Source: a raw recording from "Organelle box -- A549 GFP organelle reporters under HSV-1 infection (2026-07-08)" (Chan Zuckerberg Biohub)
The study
Live A549 human lung adenocarcinoma cells, each well carrying one GFP-tagged organelle marker, are left uninfected or infected with mCherry-tagged herpes simplex virus 1 at MOI 3 and imaged on a spinning-disk confocal.

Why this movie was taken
It is one of 32 infected fields (wells B3, C3) filmed with this marker, beside 18 uninfected fields (A3, D3), and was not chosen for what it shows. Four panels show one field. Top left: GFP-tagged TOMM70, mitochondrial outer membrane, as a maximum projection that may not span the cells' whole depth. Top right: label-free phase, one plane. Bottom left: the virus's mCherry, which fills infected cells, one plane. Bottom right: Hoechst (DNA), one plane. There are 7 frames, at 0, 3, 6, 9, 12, 15 and 18 h after virus was added; 0.351 µm per pixel. Cells can move, divide or detach unseen between frames. Fluorescence is shown at gamma 0.7 with fixed contrast, and the brightest parts can saturate. Bleaching, drift and focus are not corrected. Fields of one well may overlap and are not independent replicates.

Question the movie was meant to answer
Do the mitochondria, nuclei, cell shape and viral mCherry signal change over 18 h after virus is added, and if so when and in which cells?

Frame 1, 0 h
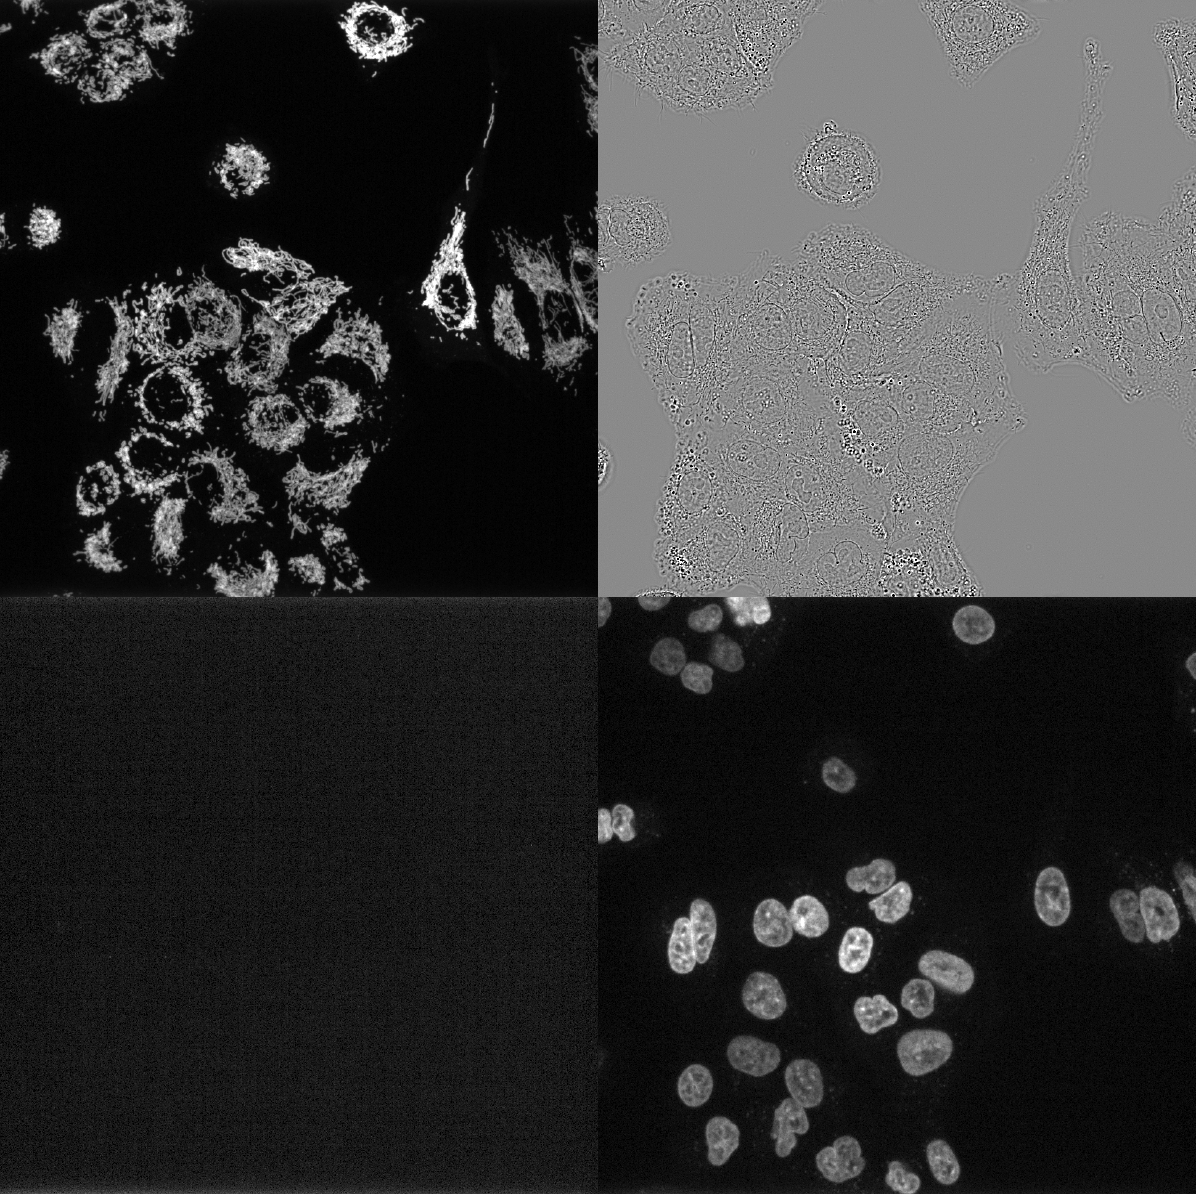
These A549 cells are lung epithelial tumour cells, most of them joined in one flat island, with smaller groups and single cells around it. Their mitochondria carry TOMM70, an outer-membrane receptor that passes newly made proteins to the import pore, so the GFP tag outlines the organelles rather than reporting their membrane potential. In healthy cells mitochondria ride microtubules while fusing and dividing. Here they form threads and short tubules, in some cells ringing the nucleus and in others gathered to one side; the elongated cell sends a single file of them into its long process. Tag brightness differs between cells, probably reflecting expression level.

HSV-1 delivers its DNA to the nucleus, where it is transcribed, replicated and packaged, so the experiment asks how nucleus, mitochondria and cell shape respond as viral genes come on. At MOI 3, about 95% of cells should receive virus if uptake is random. None shows mCherry above background yet, as expected before viral expression; this does not tell us which cells have virus bound. Nuclei are mostly smooth ovals with mottled chromatin, though several are lobed, and most cells are well spread. One isolated cell is already compact with a small surface bleb, so rounding alone will not prove infection.

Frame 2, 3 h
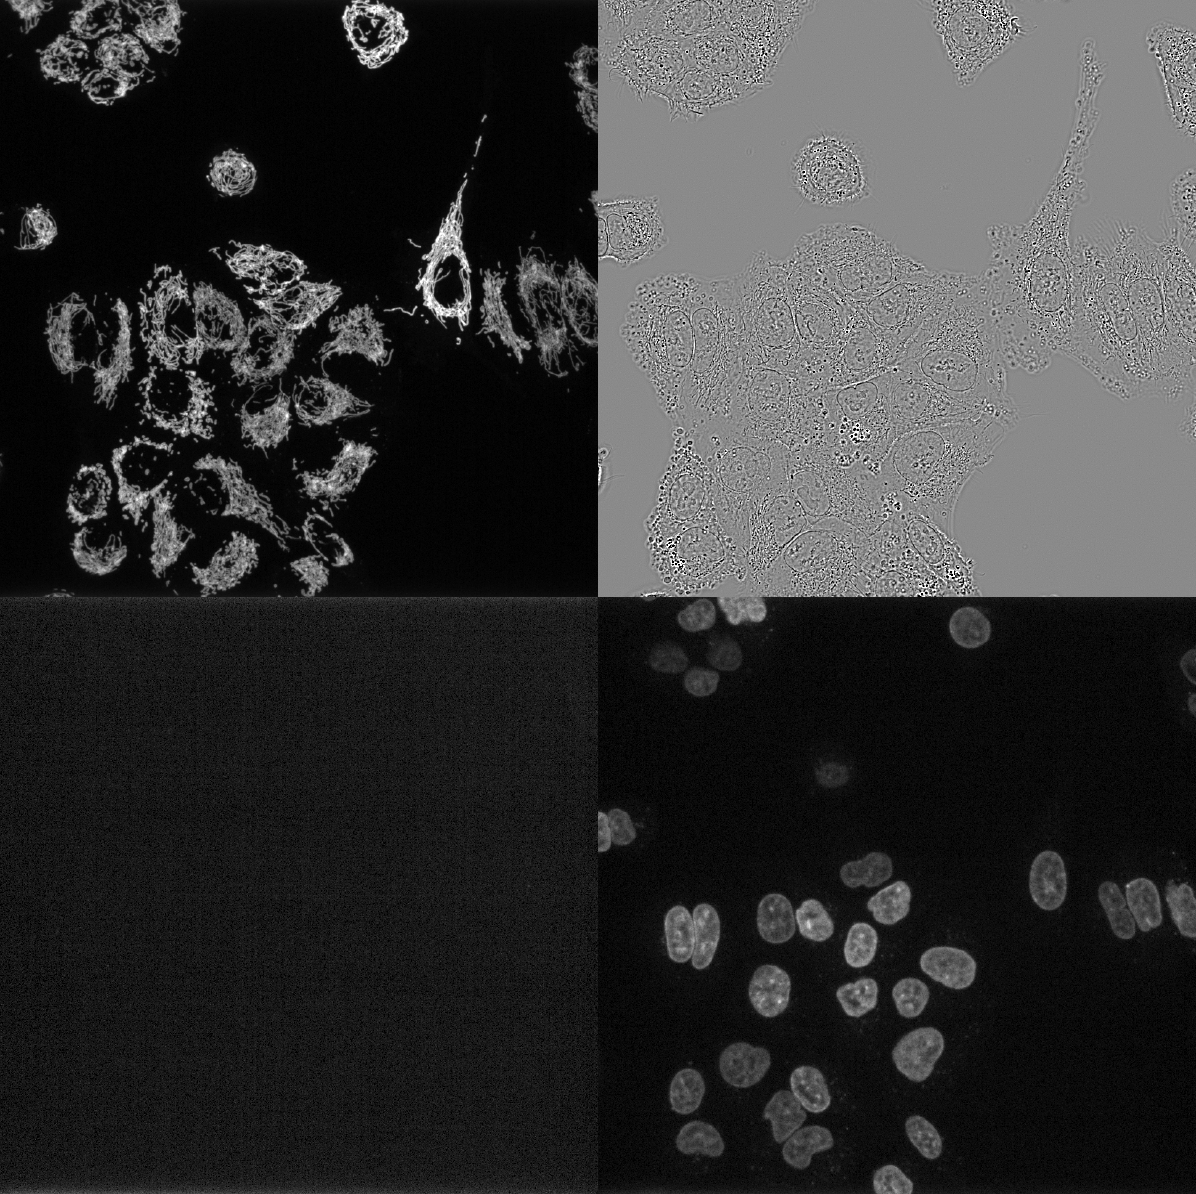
The cells' mitochondria have shifted toward longer threads before any viral mCherry is detectable. In much of the island, the TOMM70-outlined organelles now run as longer, smoother filaments, and the compact isolated cell has replaced a clump of short pieces with coiled threads. Traced segments are about a quarter longer on average than at 0 h. Two other infected fields lengthen equally, while three uninfected fields change by about -4 to +11%, so recovery from handling or sharper focus alone is an unlikely explanation. The shift probably reflects an early response to virus, with fusion outpacing division or extension along microtubules. In infected mouse fibroblasts, mitochondria also elongate by 4 h (PMC11045090). The response is uneven: some cells on the island's left side still hold mostly short mitochondria around the nucleus.

In other work, HSV-1 is typically making immediate-early and early proteins by 3 h, so absent mCherry does not mean absent infection. Nuclei keep their smooth or lobed outlines; their Hoechst signal falls by about a third, more than in uninfected fields, so bleaching alone may not explain it. Most cells remain spread. The compact cell has lost its bleb and drawn in by about a fifth of its area, but there is no general cytopathic change yet.

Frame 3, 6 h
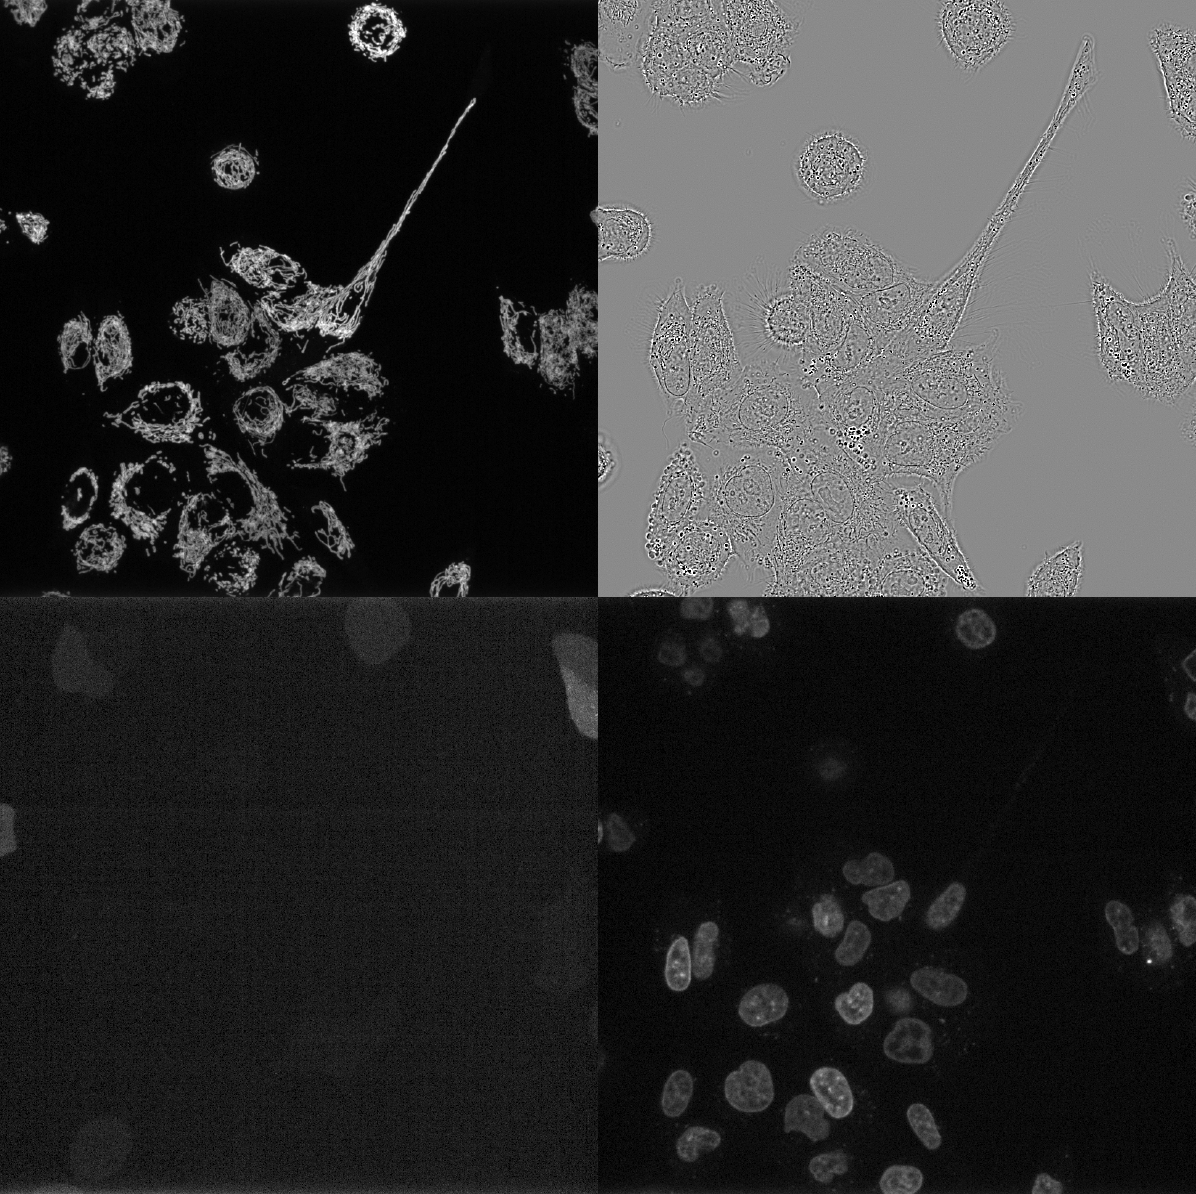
The cells pull in as viral gene expression first becomes detectable. Gaps open through the once continuous island, the left-hand pair separates from it, and retreating edges leave fine fibres; cell cover falls from 55% to 47% of the field. Uninfected fields keep spreading over these hours, and two other infected fields also shrink, so retraction is probably an early infection effect, even though most of the island is still mCherry-dark.

mCherry itself is very uneven: it faintly fills a handful of cells, most clearly one at the right edge and one at the left, with weaker signal in the upper-left cluster, the isolated cell at the top and a cell at the island's lower left, and barely any in the right-hand group and the island's lower right. Exposed edges may be easier to infect, though differences in virus dose or expression speed could also explain this.

The top mCherry-positive cell has rounded, its mitochondria are now short pieces ringing the nucleus, and its Hoechst is stronger at the nuclear rim, perhaps as viral replication displaces chromatin. An mCherry-dark island cell has also rounded, with short mitochondria.

The elongated cell has moved its body and nucleus toward the island while its far tip stayed anchored, stretching the process, where mitochondria now line up in long parallel threads.

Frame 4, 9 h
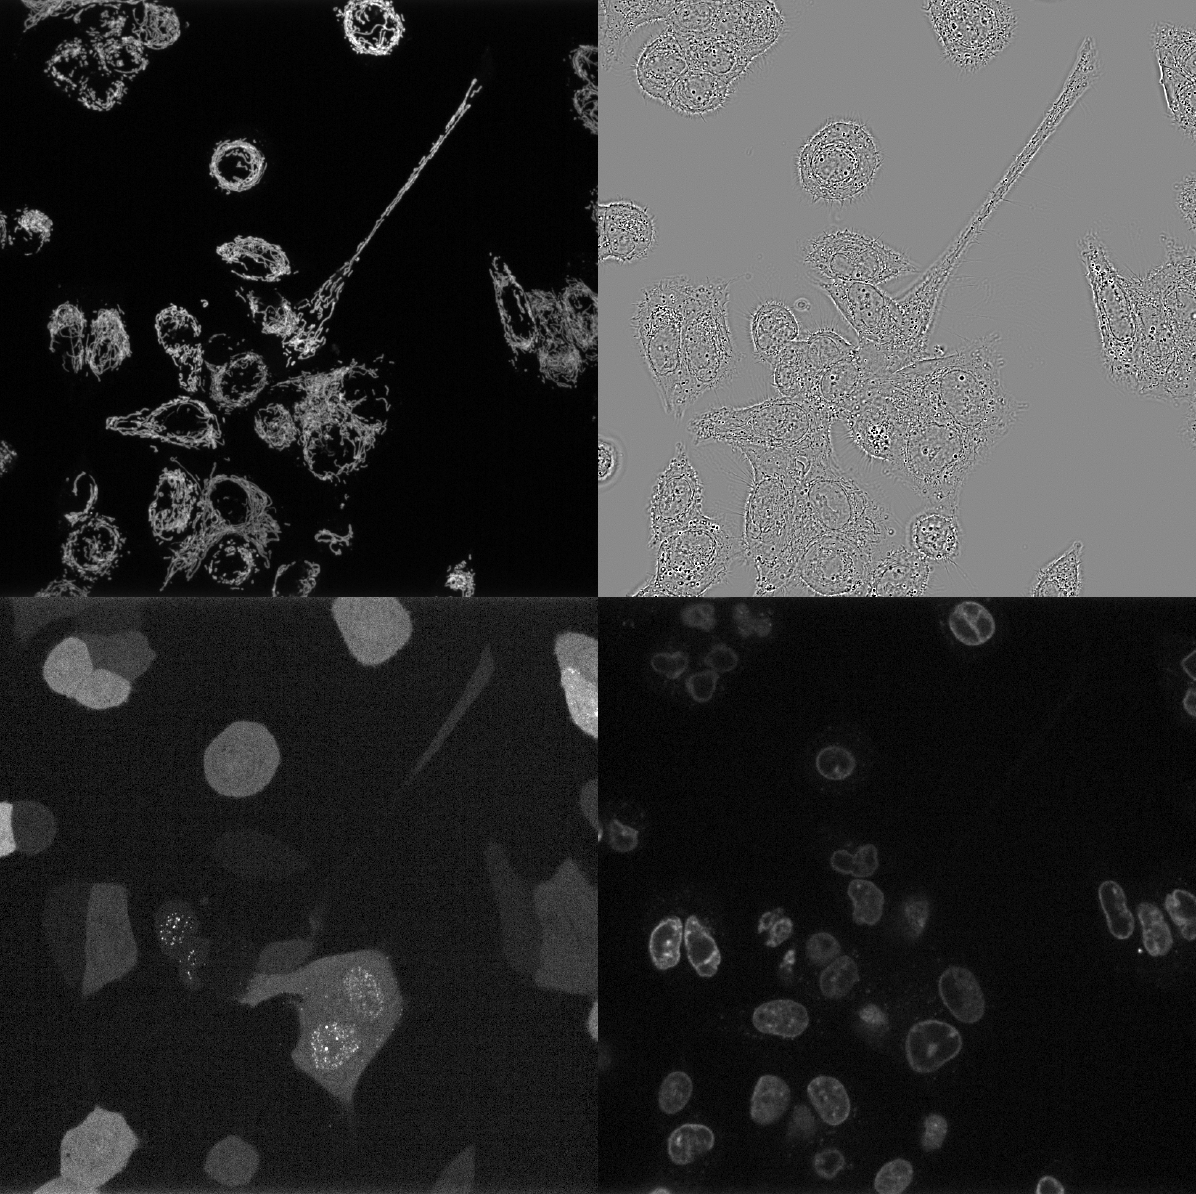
Viral gene expression has spread and intensified: most cells at the exposed edges, plus the isolated ones, now fill with mCherry, while the island's lower interior stays mostly dark. That strengthens the case for edge cells being infected first or more heavily. The isolated compact cell went from dark to bright within three hours.

Nuclei are being remodelled too. In the top cell, DNA is pushed to the rim and into thin septa, and the isolated cell and the left-hand pair also have bright rims with darker interiors. This is probably chromatin displaced by viral replication compartments.

Two nuclei at the island's right side hold bright mCherry foci within evenly filled cytoplasm with no visible border, and mitochondria crowd between them. Cell fusion is possible, but a close pair with matching expression isn't excluded. The foci may be viral assemblies.

The rounded, mCherry-dark cell noted at 6 h probably was infected: similar foci now appear there. Mitochondria in many mCherry-positive cells remain threadlike, so fragmentation isn't a general response yet.

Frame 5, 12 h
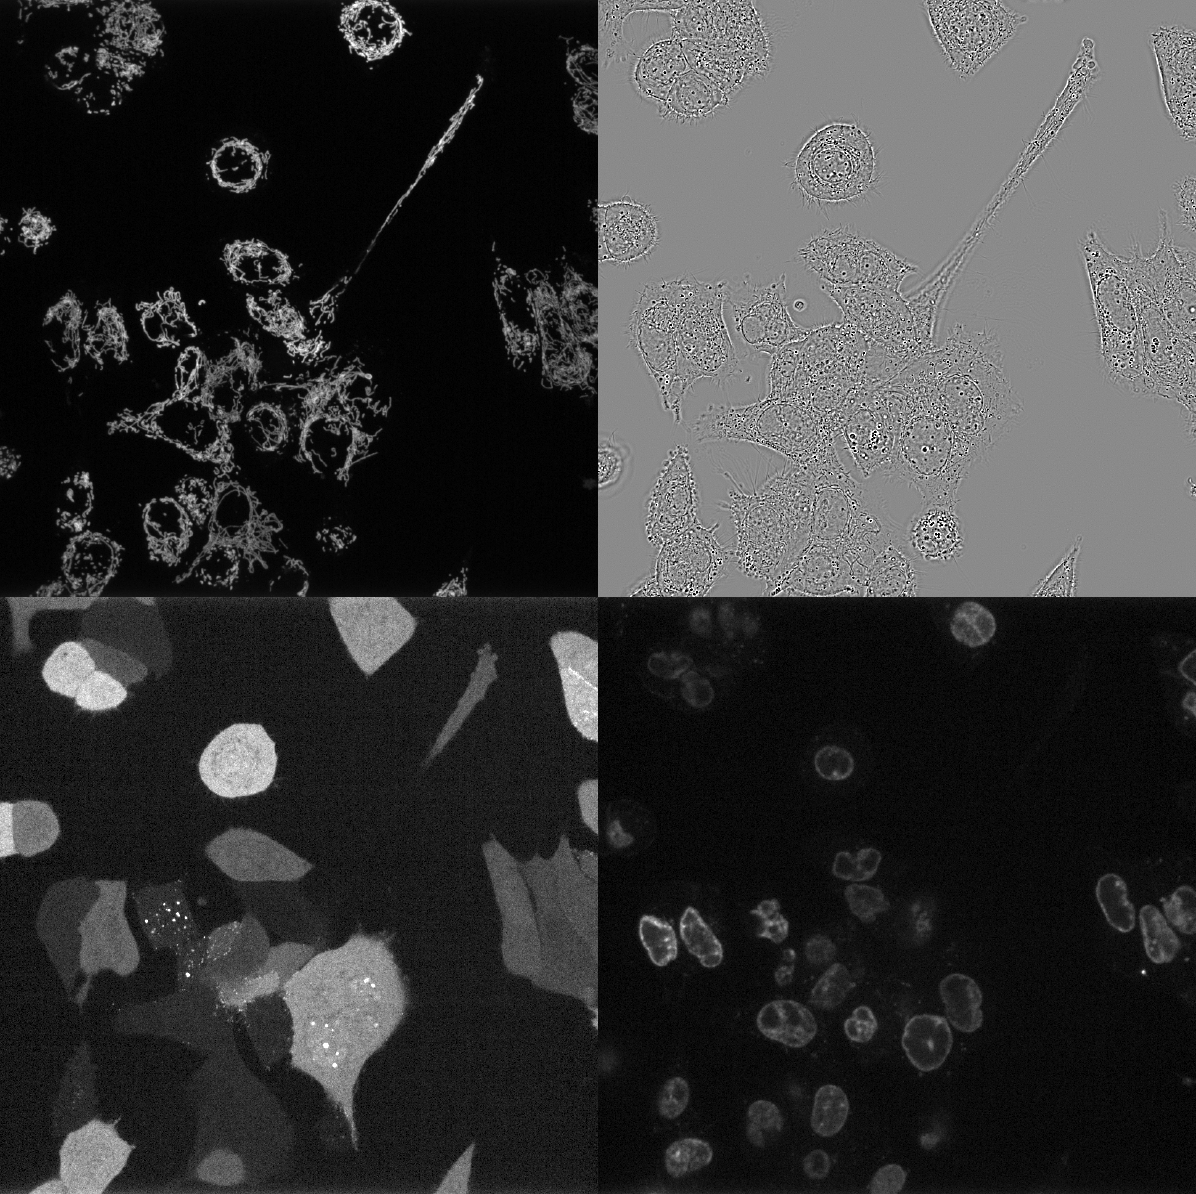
Viral expression has now reached the island's interior: lower and central cells that were dark at 9 h carry faint mCherry, while the edge and isolated cells have brightened further. Later arrival or slower expression in the interior would both fit this, as would spread from neighbours. The tapering left island cell and the cell below it, which held separate mitochondrial networks at 9 h, now share one even mCherry level with no visible border, so they may have fused.

In the binucleate area the two nuclei have come into contact, and the many fine nuclear foci have become fewer, larger spots as the diffuse signal rises. The small cell on the island's left side shows the same shift, so the foci probably coalesced, though some may have dissolved. Puncta also form a loop around a brighter patch over a neighbouring nucleus and line a cell margin, perhaps viral assemblies at cell borders.

Mitochondria begin shortening, but only in some cells: the lower-left spindle cell swaps a curved thread for dots, and a small lower island cell and the outermost cell of the right-hand group hold short rods. This is consistent with increased division or reduced fusion. The left-hand pair, the rest of the right-hand group and central cells keep threads.

The top cell and the small island cell have spread again, so their earlier rounding was reversible, not secure evidence of cytopathic change.

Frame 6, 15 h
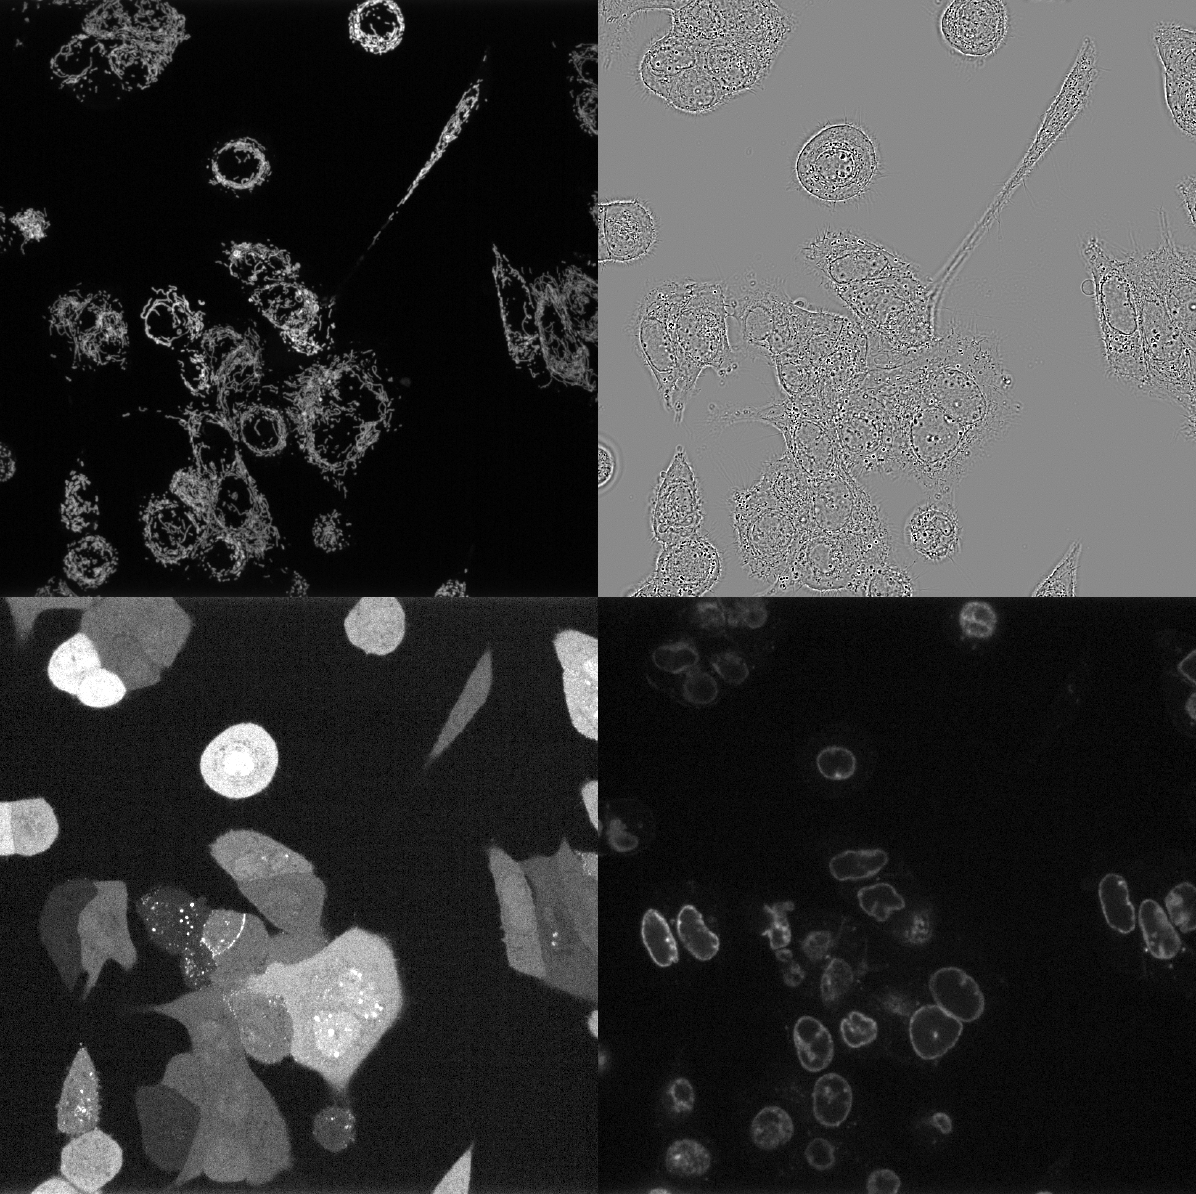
Late viral infection now dominates: nearly every cell carries mCherry, and the island's interior is catching up with its edge. Foci appear or strengthen in more cells, including the upper island cell, the lower-left spindle cell and the small round cell below the binucleate area. In the compact isolated cell, mCherry now peaks over the nucleus.

At one contact in the island, scattered puncta have become a nearly continuous bright arc. It separates areas of different brightness and encloses more than the nucleus, so it probably follows a cell border. In other work, HSV-1 directs virions to junctions for cell-to-cell spread (PMC8704881), which would fit.

Many nuclei have smoother outlines with thin DNA rims and emptier interiors, as expanding replication compartments would produce; in uninfected fields DNA stays spread through the nucleus. Mitochondria are now shorter across much of the field, reversing the early lengthening; the lower-left spindle cell holds only short pieces. The binucleate area's mitochondria form one ring around both touching nuclei, strengthening the fusion case, and the tapering cell and the cell below still share one mCherry level without a border. The elongated cell's narrow neck has lost most of its threads. The top cell has rounded again, but I see no clear lysis.

